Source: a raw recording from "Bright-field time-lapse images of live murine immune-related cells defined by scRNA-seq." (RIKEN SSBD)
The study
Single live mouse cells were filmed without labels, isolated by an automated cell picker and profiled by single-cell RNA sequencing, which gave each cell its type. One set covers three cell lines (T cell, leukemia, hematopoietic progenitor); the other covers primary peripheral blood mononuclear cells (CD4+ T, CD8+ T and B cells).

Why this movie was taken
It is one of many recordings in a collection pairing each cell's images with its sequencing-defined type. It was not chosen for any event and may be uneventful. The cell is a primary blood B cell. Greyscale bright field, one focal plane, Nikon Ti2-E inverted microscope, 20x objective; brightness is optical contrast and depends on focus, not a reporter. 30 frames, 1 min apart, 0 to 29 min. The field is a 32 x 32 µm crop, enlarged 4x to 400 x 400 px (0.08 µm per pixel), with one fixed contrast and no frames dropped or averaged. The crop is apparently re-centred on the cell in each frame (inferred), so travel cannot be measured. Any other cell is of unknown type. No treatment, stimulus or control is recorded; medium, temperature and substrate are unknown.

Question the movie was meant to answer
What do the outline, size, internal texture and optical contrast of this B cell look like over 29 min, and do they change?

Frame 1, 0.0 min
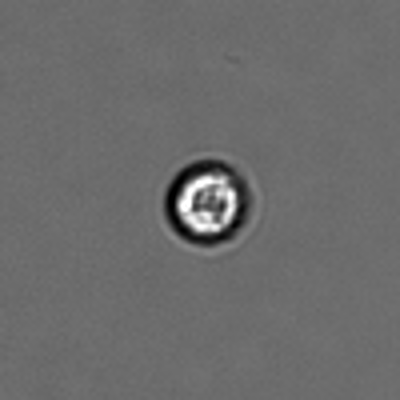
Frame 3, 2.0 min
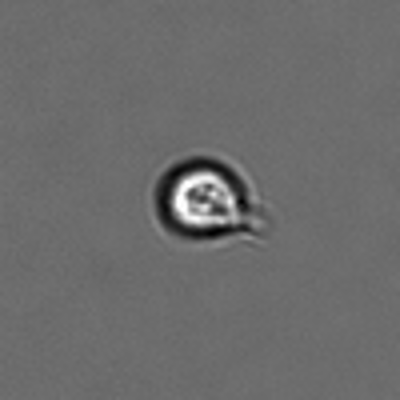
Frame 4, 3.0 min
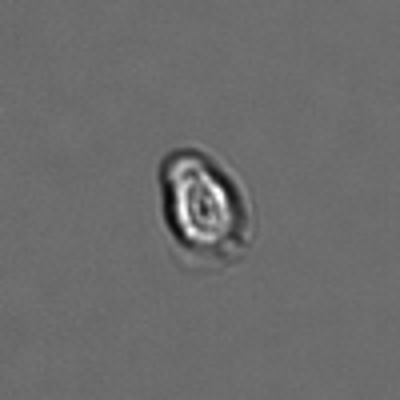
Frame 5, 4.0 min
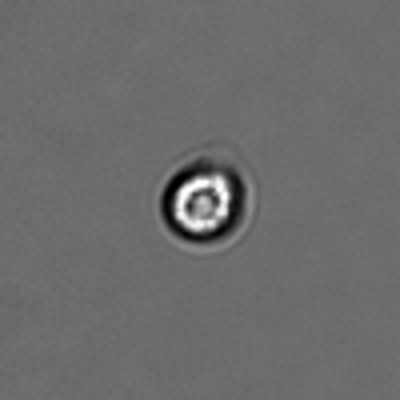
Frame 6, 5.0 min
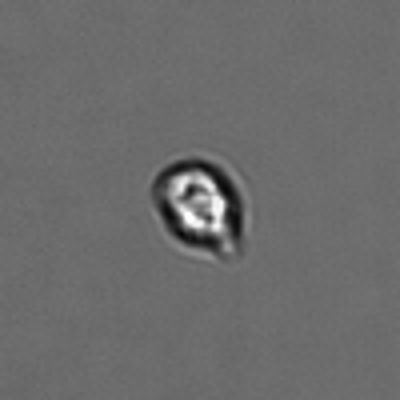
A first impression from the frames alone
Rounding recurs at a nearly regular interval of about 4 min. Seen: compact outlines fall at 0, 4, about 7, 12, 16, 20, 24 and 28 min. The 24-25 and 28-29 min pairs look alike: round, then oval with a crescent beyond the leading end. The notes report repeated rounding but leave its regularity open. Inference: an excitable actomyosin or RhoA/calcium rhythm could set the interval. A rival is passive rolling. At about 8 µm/min net travel, a 7 µm cell that rolls with partial slip near a wall would turn roughly once in several minutes, so a lopsided cell could look round once per turn. With 1 min sampling a faster rhythm could also be aliased, and compact frames were picked by eye.

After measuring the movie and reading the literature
B cell rounds repeatedly; four-minute clock unproven
One crawling mouse B cell repeatedly changes between compact and stretched shapes and was compact in all seven usable four-minute frames, but the rhythm tests disagree, irregular cycles could give the same pattern, and none of five other cells shows it.

The proposed test of a clock came out negative. Autocorrelation of the outline shows no peak above shuffled frames (aspect ratio p=0.41; radial variation p=0.66), the periodogram is null, and gaps between minima are no more regular than shuffled. Two other needed tests, faster filming and comparing interval with distance travelled, cannot be run.

What is seen is one B cell that repeatedly draws in its protrusions and sends out new ones: a tail, a knob, a fan, a crescent. In 7 of 7 usable frames at multiples of 4 min it is rounder than the median of the remaining frames, by three measures, and 6 of 7 are local minima. The 20 min frame was left out because a blurred object touches the cell. The reader's list needs correcting: the second dip is at 8-10 min and triangular, and 12 and 16 min are only moderately compact. Several other frames (1, 9, 10 min) are as compact.

A test suited to brief dips prefers 4.0 min after searching periods and phases (radial variation p=0.002, aspect ratio p=0.042); correcting across three measures gives p=0.033. The pattern was noticed before being tested on the same 30 points, and a blind search fails in each half. Irregular cycles averaging 4 min score as well in 4-22% of simulations. The autocorrelation test is weak (52-74% power), so its null does not exclude a rhythm either.

Imaging is not the source of a cycle: background shows none in six movies. But a single plane can make a tilted cell look round, and one-minute sampling can turn a 48 s or 80 s rhythm into 4 min. None of five other cells repeats the pattern (0 of 5), yet none deforms in a sustained way, so replication in motile B cells is untested; one T cell makes a single large protrusion.

Irregular active crawling without a clock is the best reading (about 65%), a real rhythm about 25%, rolling about 5%. Rolling is disfavoured because protrusions change form and intermediate views do not recur every 4 min. RhoA, calcium and actomyosin are untested.

Nearest known is PMC8173256: T cells rounding with a 211.8 s cAMP cycle. That exact period would not normally produce this pattern. Faster shape changes are known in mouse T cells and CLL cells. What is left as new is small: one normal B cell with a possible, unproven interval. The source record is silent. Filming many motile B cells every 2-5 s would decide it.

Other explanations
1. Quasi-regular cell rhythm, true period about 4 min or aliased (25%). For: comb p=0.033 family-wise. Against: all nulls above. At 1-min sampling 48 s or 80 s rhythms also appear as 240 s; published T-cell (about 100 s) and CLL (<20 s) shape changes are fast enough to be undersampled. Aliasing needs steady phase: an 80 s rhythm with 2% jitter passes the comb in 93% of simulations, with 10% jitter in 17%; a 4-min rhythm with 10% jitter in 49%; a 3.53-min (CEM T-cell) rhythm in 0-2%, so that exact published period does not fit.
2. Passive rolling of a lopsided cell (5%). For: fixed-comb area smaller (p=0.022); image similarity at lags 4 and 5 is slightly raised (0.55, 0.54 v 0.51 at lag 1). Against: the lag-4 rise goes when comb frames are excluded (0.49 v 0.51 at lag 3), so intermediate views do not recur once per turn; protrusions change form. The direct test, interval against distance, cannot be run on a re-centred crop.
3. Acquisition or focus cycle (<3%). Background mean and noise show no 4-comb in six movies (p 0.23-0.87). Ring contrast drifts once from dark to bright; background noise has a slow 15-min trend (p=0.045), not 4 min.
4. Touching object at 20-22 min: frames omitted, comb remains.

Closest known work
Nearest: PMC8173256 (opened): human CEM T cells on VCAM-1/CXCL12 glass at 37 C that failed to migrate made repetitive elongation/retraction cycles with cAMP oscillations of 211.8 +/- 11.7 s (N=29), roundness oscillating at the same frequency. Same: lymphocyte, repeated rounding, minutes period. Differs: T-cell line, stimulated substrate, 10 s sampling, signal measured. Left as new here: only that one unlabelled primary mouse B cell shows repeated rounding, with a possible but unproven interval.
PMC9090490 (opened): primary mouse CD8+ T cells in collagen, shape oscillation about every 100 s in run mode. Differs: cell type, 3D, period.
PMC3995717 (opened): CLL B lymphocytes change between round and irregular forms within <20 s; no period given in passages read. Differs: human leukaemic cells.
PMC9763939 (opened): mantle cell lymphoma B lines oscillate on the spot through protrusive activity; no period in passages read.
PMC2581918 (opened): Dictyostelium shape oscillation, 2.5-3.5 min. Differs: organism.
PMC11378911 (abstract only): excitable Rho in endothelial retractions; analogy only.

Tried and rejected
Tight 'body' threshold failed after 19 min as ring contrast fades; its AR=1.00 values are artefacts. Hand-drawn masks force frame 21 round, so frames 21-23 were omitted instead. Gap regularity rejected as evidence. Whole-image similarity as a rolling test was inconclusive to negative. Distance test and faster sampling cannot be run. All 10 searches used; no normal B-cell period found. DATA PROCESSING: re-centring hides travel but does not alter outline shape; bicubic enlargement smooths edges but cannot make a 4-frame cycle; no averaging or dropped frames. Single-plane projection can: a body elongated along the optical axis looks round, so some 'rounding' may be tilt. One-minute excerpting can create an apparent 4-min interval by aliasing.

